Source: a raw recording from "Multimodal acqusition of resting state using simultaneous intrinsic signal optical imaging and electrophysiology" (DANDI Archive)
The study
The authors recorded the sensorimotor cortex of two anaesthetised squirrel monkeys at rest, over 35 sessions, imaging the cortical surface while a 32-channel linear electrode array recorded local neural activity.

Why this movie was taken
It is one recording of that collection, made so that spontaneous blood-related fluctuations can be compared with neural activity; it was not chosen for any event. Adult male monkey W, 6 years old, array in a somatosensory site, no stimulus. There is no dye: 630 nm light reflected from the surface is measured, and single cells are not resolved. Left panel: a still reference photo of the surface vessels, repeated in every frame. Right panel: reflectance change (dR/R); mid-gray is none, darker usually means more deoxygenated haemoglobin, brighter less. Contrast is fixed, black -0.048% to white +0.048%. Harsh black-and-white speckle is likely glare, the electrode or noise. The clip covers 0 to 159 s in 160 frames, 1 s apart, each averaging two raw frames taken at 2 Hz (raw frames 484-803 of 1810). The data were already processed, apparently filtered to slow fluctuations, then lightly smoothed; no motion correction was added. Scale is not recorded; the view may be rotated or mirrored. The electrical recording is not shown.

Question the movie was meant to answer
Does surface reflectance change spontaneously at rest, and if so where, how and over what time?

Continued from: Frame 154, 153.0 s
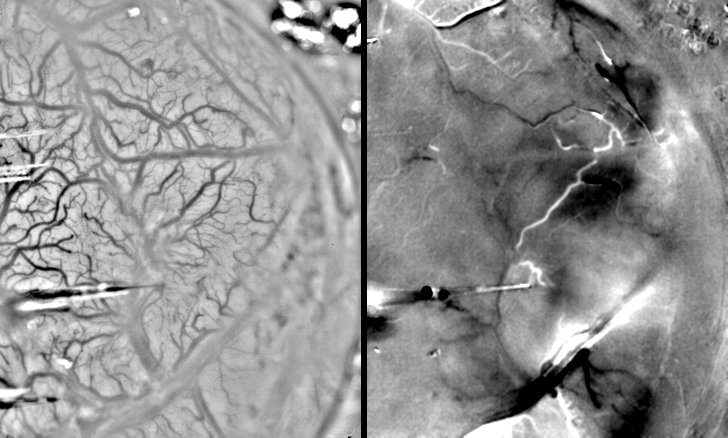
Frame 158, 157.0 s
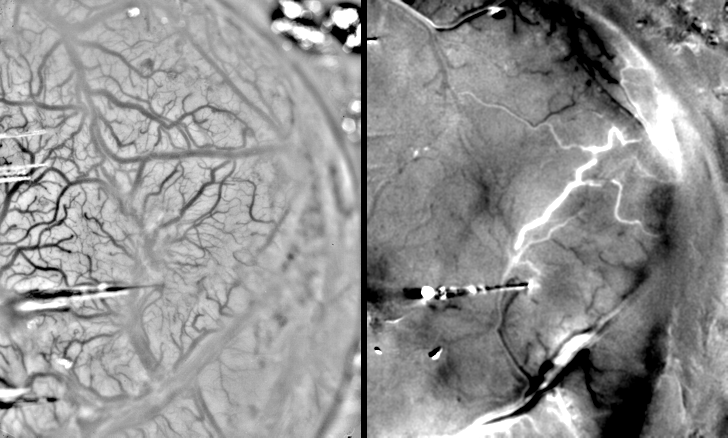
The trunk passes its fresher blood, or lower blood volume, to the electrode tip as a second inlet opens behind it. Its bright column widens, meets the tuft's outlet at 155 s and brightens the tip end of the connecting vessel by 157 s, while that vessel's lower stretch stays dark. The dark tissue beside the trunk fades by 156 s. Its branch brightens from the outer end at 154 s, while the tissue is still dark, and reaches the trunk by 157 s, so this fresher blood probably comes from beyond the dark patch. The far tree's stem also brightens from its distant end toward the trunk, strengthening the case for a shared outflow.

Margin tissue near the trunk's origin turns intensely bright, perhaps from extra inflow, while neighbouring tissue toward the border vessel's far end darkens. Beyond that vessel, a dark tissue band spreads after its vein tree darkened. Thus spontaneous changes last seconds and remain local and out of phase; without the electrical trace, neural drive and vasomotion cannot be separated.

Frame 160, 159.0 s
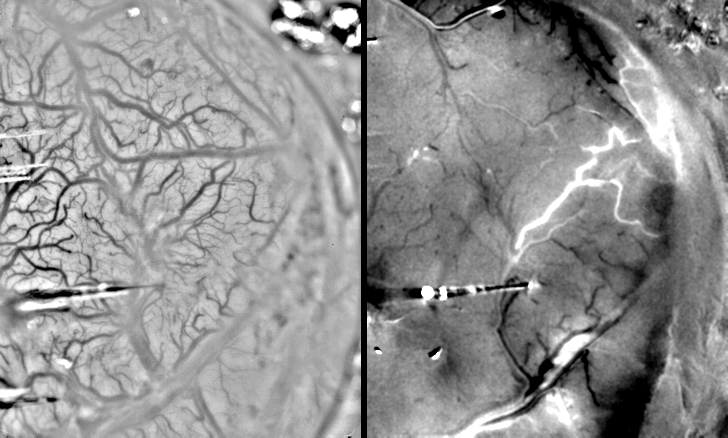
The veins converging at the electrode tip again carry opposite phases. Fresher blood, or lower blood volume, still fills the trunk, and its branch now joins it as one continuous bright column: the gap at their junction closes by 158 s and the branch's inner end thickens by 159 s. The tuft's bright arc disappears by 158 s and small dark vessels remain there, while the connecting vessel's thin bright stream fades and its dark column persists. The brightening I noted there at 157 s therefore did not progress downstream, probably because darker blood from the tuft dominates the mixture.

Tissue leads veins in two places. Behind the trunk, a diffuse dark patch fades as fine veins converging on the tip darken; at the margin, bright tissue fades while its veins stay bright. The far tree's stem also fades. The resting cortex thus ends as it began, with local, out-of-phase changes whose neural or vasomotor origin this imaging cannot decide.

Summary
Capillaries in the anaesthetised monkey's cortex exchange oxygen with neurons and glia, then empty into small veins that merge into larger ones. At 630 nm, darkening probably reports more deoxyhaemoglobin, or more blood, and brightening the reverse.

With no stimulus, these beds and veins kept changing. The trunk vein was bright at 43 s, dark by 50 s and bright again at 77 s. Most of its swings spread from margin to tip within 1-3 s, as drainage would, but those near 48, 70 and 115 s spread the other way, so tributaries with separate timing must also set its colour. At 94-97 s the tuft at the electrode tip brightened before the vessel leading from it to the border vessel, suggesting drainage that way. Tissue near the border vessel darkened strongly by 117 s and was bright at its far end by 123 s, as the next stretch reached its darkest. The trunk brightened near 138 s, but the tuft and connecting vessel only near 142 s, together. A dark phase followed in the trunk at 145-148 s, then another bright one by 153 s. Neighbouring beds were often in opposite phase.

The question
Yes: reflectance changes spontaneously, and the movie shows this clearly. Changes are strongest along branching veins, with broader, softer patches in tissue. Single phases last roughly 3-20 s and recur irregularly, but nearly all variation lies between about 0.01 and 0.1 Hz, so the filter helps set these durations. The strongest saturate the ±0.048% display, so their true size is unknown. The field average is nearly flat, as if removed in processing. That can create opposite signs (PMC4923135) and hides any shared systemic swing. It does not create the shifting phase relations between the same veins, and the largest single spatial pattern holds only about a fifth of the variance, so much of the activity is local. In human sensorimotor cortex, slow oxygenation oscillations are also confined to local regions (PMC6099526).

The cause is only partly addressed. One wavelength cannot separate oxygenation from blood volume, and the filter may shape rebounds. A rigid shift of the image accounts for under a tenth of the border vessel's changes, so movement is a minor cause. Without the electrical trace, neural drive and vasomotion remain unresolved.

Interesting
1. Tissue does not generally change before its vein. In single episodes it did, as at the margin (tissue bright by 132 s, veins at 136-138 s), but over the whole clip veins are synchronous with nearby tissue or about 0.4 s ahead, and the same holds in another recording from this monkey. Large surface veins may thus mostly mirror their beds within a second. Confidence is moderate; lagged correlation on unfiltered, multi-wavelength data with laser speckle flow would test it.

2. Blood streams probably stay unmixed in veins. The two sides of the connecting vessel follow different inlets, one the feeders behind the electrode, the other the tip's veins, with opposite signs near 46, 65 and 76 s; dark inflow also runs down one side of the border vessel at 90 and 153 s. One vein can thus report several beds. Confidence is fairly high; tracking red cells or a dye bolus would test it.

3. Neighbouring branches sharing an outflow take opposite phases (130-133 s), suggesting control finer than a venous territory. I am confident of the pattern, not its cause. Imaging arteriole diameter with the array recording and blood pressure could separate local vasomotion, neural drive and systemic effects.

